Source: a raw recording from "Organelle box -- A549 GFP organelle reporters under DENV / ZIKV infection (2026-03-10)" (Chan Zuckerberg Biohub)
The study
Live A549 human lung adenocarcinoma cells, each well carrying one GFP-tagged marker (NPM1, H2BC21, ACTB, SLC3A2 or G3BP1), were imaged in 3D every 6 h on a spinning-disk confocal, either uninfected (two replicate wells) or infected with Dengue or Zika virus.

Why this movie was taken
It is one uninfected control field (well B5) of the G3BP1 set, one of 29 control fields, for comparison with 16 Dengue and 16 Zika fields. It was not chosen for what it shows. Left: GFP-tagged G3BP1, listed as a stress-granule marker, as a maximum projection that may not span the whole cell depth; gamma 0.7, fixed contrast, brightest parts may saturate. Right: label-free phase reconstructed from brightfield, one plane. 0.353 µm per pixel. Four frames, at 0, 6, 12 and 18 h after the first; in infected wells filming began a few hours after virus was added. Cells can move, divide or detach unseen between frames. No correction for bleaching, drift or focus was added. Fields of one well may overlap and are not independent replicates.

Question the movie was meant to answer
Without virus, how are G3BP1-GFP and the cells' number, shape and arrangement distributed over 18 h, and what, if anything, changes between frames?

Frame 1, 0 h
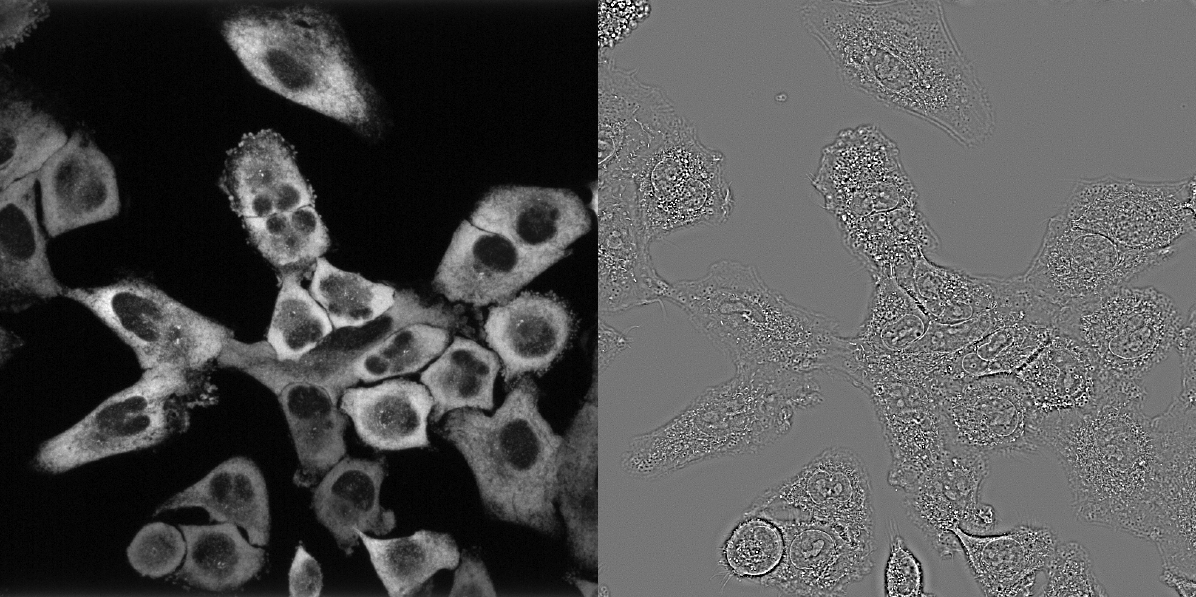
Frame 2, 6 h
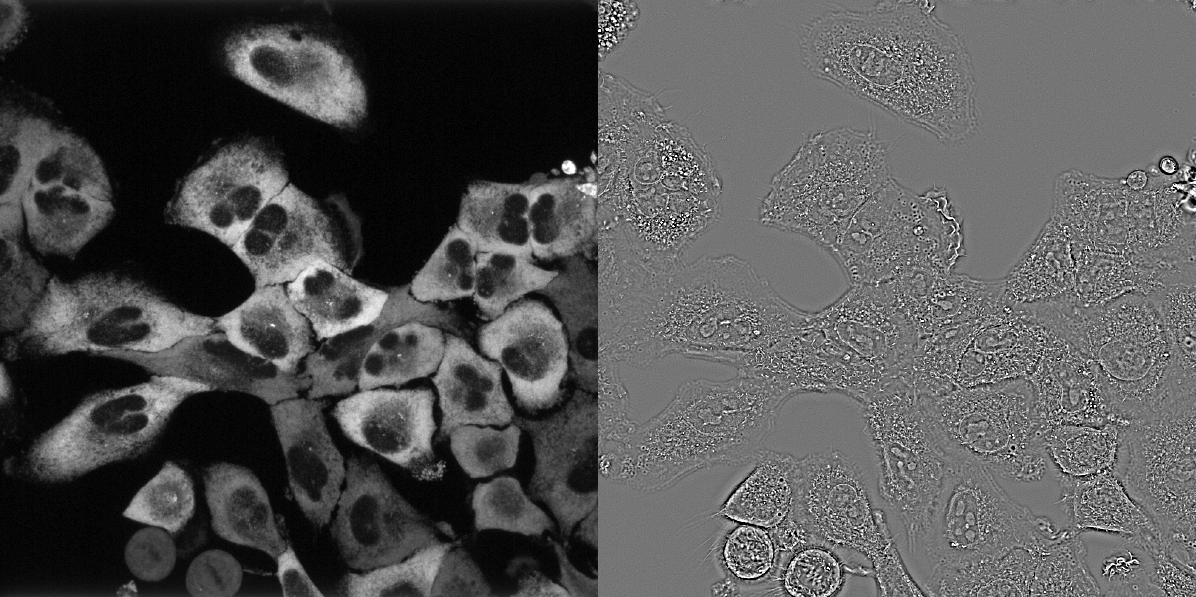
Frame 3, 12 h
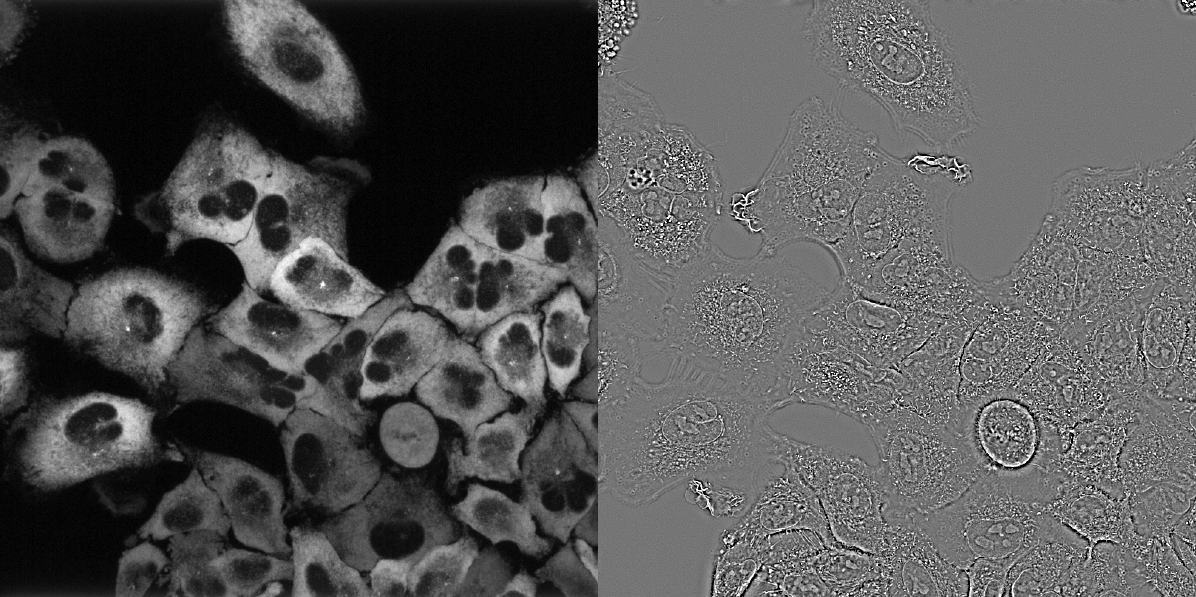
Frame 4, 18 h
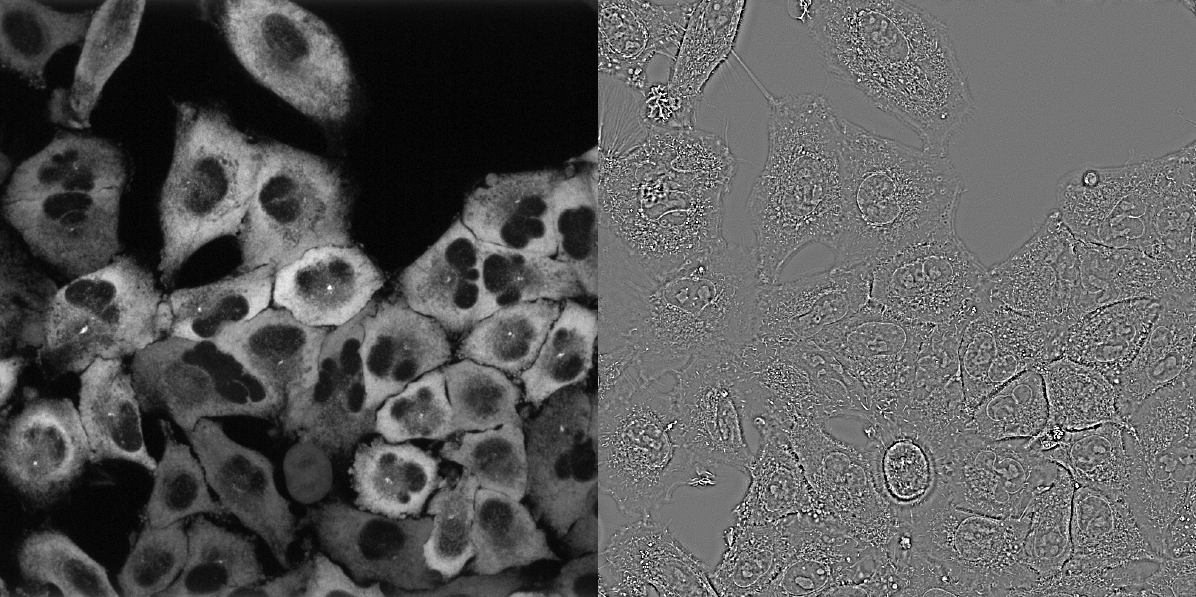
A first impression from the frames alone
Juxtanuclear G3BP1 spots are missing from mitotic cells and present again in presumed daughters. Frames: many interphase cells hold a compact G3BP1 spot or small cluster beside the nucleus. The four rounded cells with chromosome-like bands show an even signal, with no spot and no pair of spots at the poles. Knowledge: centrosomes persist as two poles in mitosis, whereas centriolar satellites and many RNA condensates disperse. Inference: if these cells had spots before division, G3BP1 is not fixed to the centrosome core. It may sit in a condensate or satellite-like body that dissolves at mitotic entry and re-forms. Cell rounding, a limited projection depth or four cells that never had spots could give the same picture.

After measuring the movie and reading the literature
G3BP1 spots are scarce in dividing cells
Five of six dividing cells lack the small bright dot of the RNA-binding protein G3BP1 that most resting cells show, but the sixth has a dot about where a spindle pole should be and eight presumed newly divided cells lack one too, so it is not shown that the dot dissolves at division and returns in daughters.

Two tests went against the claim or could not be run, so they come first. No cell can be followed through division at 6 h spacing, and 0 of 8 presumed newly divided cells in three fields has a score above 1.4 (1.10-1.37). Return in daughters is therefore not shown. Nor is the signal even in all four of the reader's mitotic cells: 1 of 4 has a compact focus, 1.78 times the cell median, about 7 µm from the plate centre on roughly the spindle axis. It is absent at that pixel in the other main frames. It may be a spindle pole or an unrelated granule; no marker decides.

What is seen is a scarcity. G3BP1, which nucleates stress granules, is mostly diffuse in these uninfected A549 cells, with a dot or cluster beside the nucleus in many. Scored by one detector, 73% of 120 interphase instances exceed 1.4 and 64% exceed 1.5. Of six mitotic cells in three control fields, 1 exceeds 1.4 and none 1.5. Fisher p is 0.009 against all cells and 0.018 against dim ones, or 0.026 and 0.049 with a smaller search radius. Repeat views of the same cells make these optimistic. Synthetic dots equal to the local level were found in 92-100% of tries, but half-level dots were often missed, so weak dots may remain.

The cause is untested. The projection could have produced this: all 4 measured metaphase plates fall to 0.42-0.48 of the cell median, which a full-depth maximum would fill with cytoplasm. The slab is probably thin (inference), and a tall cell's pole can lie outside it. Some tall cells without a plate also score low (1.29; 1.14-1.46 in one cell over four frames). Against this, a rounded cell at 0 h (1.49) and a prophase-like cell (1.80) keep their dots.

Stress granules, P-bodies and centriolar satellites are already known to disperse in mitosis. The nearest paper opened, PMC8626422, says so for the first two. What is left as new is only the scarcity of an unstressed juxtanuclear G3BP1 dot in six cells; title and abstract searches found no report of it, and the dataset has no paper.

Verdict: scarcity partly confirmed, 5 of 6; cause cannot be told. Dispersal (about 45%) and thin-slab sampling (about 40%) are nearly level. That G3BP1 is not fixed to the centrosome core does not follow. Full-depth stacks with a centrosome marker every few minutes would decide.

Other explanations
Projection artefact, about 40%: the excerpted depth could have produced this. For: plates dip to 0.42-0.48 of the cell median in all 4 metaphase cells measured; a full-depth maximum should fill them, so the slab is probably thin (inference). Some tall, non-mitotic-looking cells score low (other6 1.29; the other2 cell 1.14-1.46), and presumed post-division cells do too. Against: two rounded or broad cells keep foci (1.49, 1.80); with the plate in the slab, poles of a horizontal spindle may be as well.
Chance or cells that never had a spot, about 15%. For: 27% of all and 30% of dim instances do not exceed 1.4; mothers are untraceable. Against: Fisher p 0.009-0.049.
Focus persists at poles but weaker or split: overlaps both; half-level spots are often missed, and one pole-like focus is seen.
Bleaching: does not explain it, as three of the four frames with mitotic cells used here also hold interphase cells scored in that same frame. A fixed hot pixel does not explain the exception.

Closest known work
Nearest: PMC8626422 (opened). It states that stress granules and P-bodies are known to disassemble when cells enter mitosis and that mitotic cells resist stress-granule assembly; it describes SERBP1 mitotic 'M-bodies' whose fraction contains G3BP. Same: RNA granules lost in mitosis. Differs: DLD1 cells, arsenite or mitotic granules, no unstressed juxtanuclear G3BP1 dot. Left as new: only a scarcity of that dot in six mitotic A549 cells, cause unknown.
PMC8650133 (opened): review; centriolar satellites disappear in mitosis and reappear in interphase, DYRK3 driving dispersal. Differs: PCM1; passages read do not mention G3BP1.
PMC8097338 (opened): Hsp90-DYRK3, stress granules and mitotic SC35 speckles; no resting G3BP1 dot in the passages read.
PMC6627235 (opened): PCM1 satellite proteome; no G3BP passage returned, supplementary tables not seen.
Rai et al. 2018 was not found and not opened; known through citations. Searches for G3BP1 at centrosomes gave no paper on this dot.

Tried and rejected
Tests the claim needs: (1) following mother to daughter, impossible at 6 h; (2) full-depth stacks, not available; (3) a centrosome or satellite marker, none; (4) interphase cells matched for height, not possible from one phase plane; (5) all 29 control fields, only a few offered; (6) one detector for both cell classes, run in a check, and scarcity survives; (7) spots in presumed daughters, run in a check, came out against. Dropped: a ring-median detector that fired on edges and texture; a masked detector that hid the focus near the frame edge. Of the three island cells at 0 h near the later 6 h mitotic pair, all scored 1.49-2.23, but identity six hours later is a guess.

